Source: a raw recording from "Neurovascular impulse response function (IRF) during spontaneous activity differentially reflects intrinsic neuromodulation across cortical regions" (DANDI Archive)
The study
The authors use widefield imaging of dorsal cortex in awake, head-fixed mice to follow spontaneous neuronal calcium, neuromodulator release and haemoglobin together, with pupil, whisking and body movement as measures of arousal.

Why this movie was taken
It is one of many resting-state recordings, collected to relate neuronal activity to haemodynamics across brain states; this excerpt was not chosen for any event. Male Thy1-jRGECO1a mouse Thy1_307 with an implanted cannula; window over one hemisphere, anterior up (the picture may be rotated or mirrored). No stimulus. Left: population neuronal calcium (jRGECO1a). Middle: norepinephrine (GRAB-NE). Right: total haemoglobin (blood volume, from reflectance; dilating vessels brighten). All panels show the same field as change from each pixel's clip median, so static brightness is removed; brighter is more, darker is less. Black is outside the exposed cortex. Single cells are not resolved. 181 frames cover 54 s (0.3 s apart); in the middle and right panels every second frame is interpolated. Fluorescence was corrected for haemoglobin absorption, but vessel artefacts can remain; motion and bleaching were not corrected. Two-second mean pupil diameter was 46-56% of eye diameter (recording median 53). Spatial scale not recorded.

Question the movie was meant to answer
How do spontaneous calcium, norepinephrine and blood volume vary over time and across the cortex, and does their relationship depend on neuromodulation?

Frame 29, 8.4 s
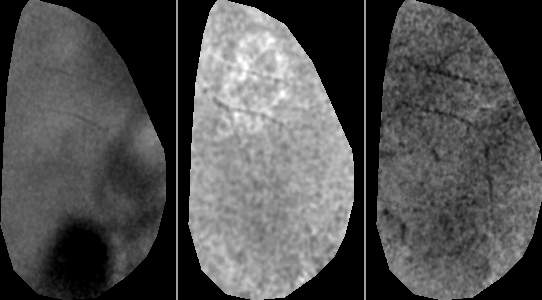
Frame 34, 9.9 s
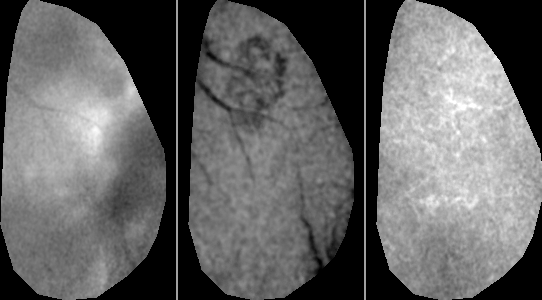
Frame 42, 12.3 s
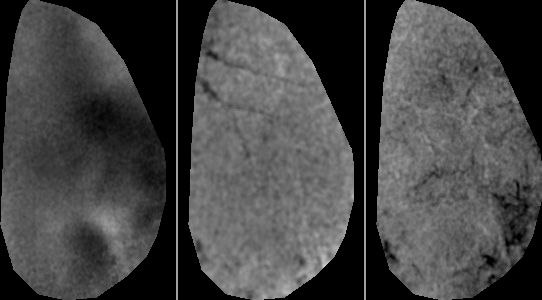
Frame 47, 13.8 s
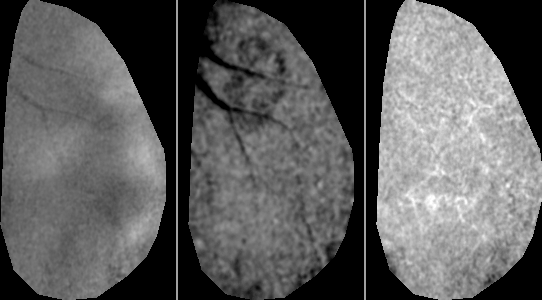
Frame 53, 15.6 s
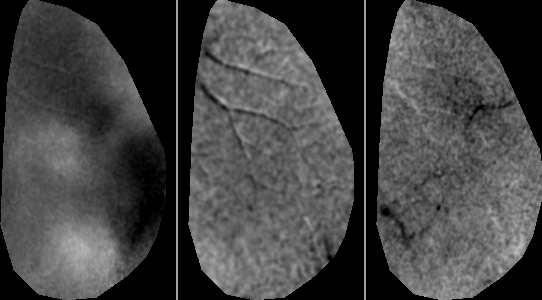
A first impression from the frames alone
A whole posterior territory switches off as a unit in an awake mouse. Seen: an oval with a fairly sharp border begins to darken at 7.5 s, is nearly uniformly dark at 8.4-9.0 s, and reappears dark at 21.6 s in a rounder form. A smaller version at 12.3 s has an active anterior-outer rim. Neither GRAB-NE nor haemoglobin shows a matching sharp patch at 8.4 or 21.6 s. The same territory can also be selectively active (15.6 s). Known from other work: awake visual cortex can enter brief low-frequency hyperpolarised episodes. Inference: this could be such an episode, a local sleep-like off state, a blink or eye movement that changes visual drive, or withdrawal of thalamic input. The background explains none of these.

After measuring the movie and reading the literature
Visual-area patch briefly dims on its own
In a 54-second recording of an awake resting mouse, one oval patch at the back of the cortex, possibly primary visual cortex, dimmed in calcium signal five times for about 0.3 to 2 seconds, four of them with nearly the same outline; what caused this was not tested.

What could not be tested comes first. Eye video, retinotopy, LFP, native-rate calcium and raw reflectance are not in the material, so the cause of the dips and the identity of the area are inference.

The dips themselves are real. In 54 s the posterior oval dims five times: frames 26-32, 43, 73, 106-108 and 137-138, two of which the first reader missed. Four of five fill one outline; the independent ones overlap the first by 0.84-0.90, against at most 0.58 in 156 non-dip frames. The event at 43 is only partial (0.58). Clipping exaggerates the blackness of the first event, but the unclipped ones are also flat inside. Clip-median subtraction sets the zero level but could not produce matching outlines at separate times.

Blood volume does show the patch, later. Local HbT fell after 5 of 5 onsets (mean -0.42 uM), though individually unusual in only 2 of 5, and coupling at this site is ordinary for the cortex, at the 77th percentile of tiles. Calcium leads by 1.2-1.5 s. The order and sign argue against haemoglobin contamination, since less blood would brighten fluorescence. GRAB-NE has no matching dark patch. Vessel-residual contrast, a proxy for motion, is unrelated to dip size (r = 0.01), although frame 137 is at the 96th percentile.

The site dims in 2 of 2 further clips of this mouse, with looser outlines (0.45-0.83), and the HbT link failed in one of them. Of two other mice, one shows a single clear posterior patch (Thy1_332, frames 33-34) and one does not. This is essentially one mouse.

Best explanation: a brief area-wide reduction in activity, probably V1 by position, as one example of modular spontaneous fluctuation; lateral cortex also dims as a territory. 'Switches off' goes beyond the data, because low dF/F is not silence. No link to pupil, whisking or movement was found, with low power. Rebound fits 1 of 5 onsets; a bright lateral neighbour, 2 of 5. A blink and an awake hyperpolarised bout remain open.

The nearest paper opened, PMC12894671, reports brief V1-wide spontaneous episodes in awake mice by voltage imaging; PMC6510533 shows V1 activity partly independent of the rest. What is left as new is a calcium and blood-volume description, mainly in one animal. The record does not mention it; the source paper was not found. I rate it a sound but modest new case of a known kind.

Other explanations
1) Haemoglobin absorption or its correction (about 5%): the dip precedes local HbT by over 1 s, and falling blood volume would brighten fluorescence. Not closed, since raw reflectance was unavailable.
2) Motion, focus (about 5%): residual vessel contrast in the calcium panel is unrelated to dip size (r = 0.01) and ordinary at 28, 29, 43, 73, 106 and 107 (15th-69th percentile); against this, frame 137 is at the 96th percentile and the HbT panel is high at 43 and 73 (90th, 89th). This is a proxy; displacement was not measured.
3) Display: median subtraction and clipping can deepen or flatten a patch but cannot place four matching outlines at separate times; 73, 107 and 137 are not clipped on average.
4) Blink or gaze shift (about 25% as cause): untested. In PMC10506534 9.4% of neurons respond to saccades and 12% of those are suppressed for all directions, so a saccade alone fits poorly; eyelid closure in a lit rig would fit.
5) Awake 3-5 Hz hyperpolarised bout in V1 (about 25%): similar duration (about 0.5 s, PMC12894671); not resolvable here.
6) Local sleep-like off period (about 15%): dip bins do not differ in pupil, whisking or movement (p = 0.85, 0.57, 0.51; 7 of 27 bins, 2 s each; low power).
7) Rebound from a large activation: 1 of 5 onsets (28) follows one; others at the 27th-72nd percentile.
8) Competition with lateral visual cortex: that spot is strongly bright in 1 of 5 (137), moderately in 1 (106), not in 3; in rec_16137852 a lateral spot is bright on average (z 3.2), so it remains open.
The remaining share is undetermined local network fluctuation.

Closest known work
Nearest: PMC12894671 (passages opened), widefield voltage imaging in awake mice with spontaneous 5-Hz bouts in V1, median about 540 ms; evoked cycles hyperpolarise the whole V1 pyramidal population. Same: brief V1-wide spontaneous episodes while awake. Differs: voltage, oscillation, retrosplenial co-involvement; no isolated calcium dip with blood volume. What is left as new here is only that description, in calcium and HbT, in mainly one mouse.
PMC6510533 (passages opened): ongoing widefield activity mostly bilateral but less so in monocular V1. Differs: correlations, not discrete negative events.
PMC4922613 (passages opened): local versus global haemodynamics in mouse visual cortex; the local part was stimulus-driven, without calcium.
PMC12632314 (passages opened): induced local OFF periods in awake mice; cites spontaneous local sleep in rats.
PMC10506534 (passages opened): saccade responses, bearing on the eye-movement rival.
PMC4686423 (abstract only): thalamic reticular activation gives regional slow waves; possible mechanism.

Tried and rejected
'No haemoglobin counterpart': rejected, it is delayed. A special HbT coupling at this site: rejected, 77th percentile of tiles. Uniform black at 28-31 as proof of uniform silence: rejected, clipping. Active rim as a rule in this movie: rejected, 2 of 5. Rebound as a rule: rejected, 1 of 5. Behaviour link: none found, low power. My first statement that neither other mouse shows such a patch: withdrawn, Thy1_332 has one event. Relative-only dips with bright raw signal (rec_16137853 frame 13; rec_16137852 frame 71): not counted.

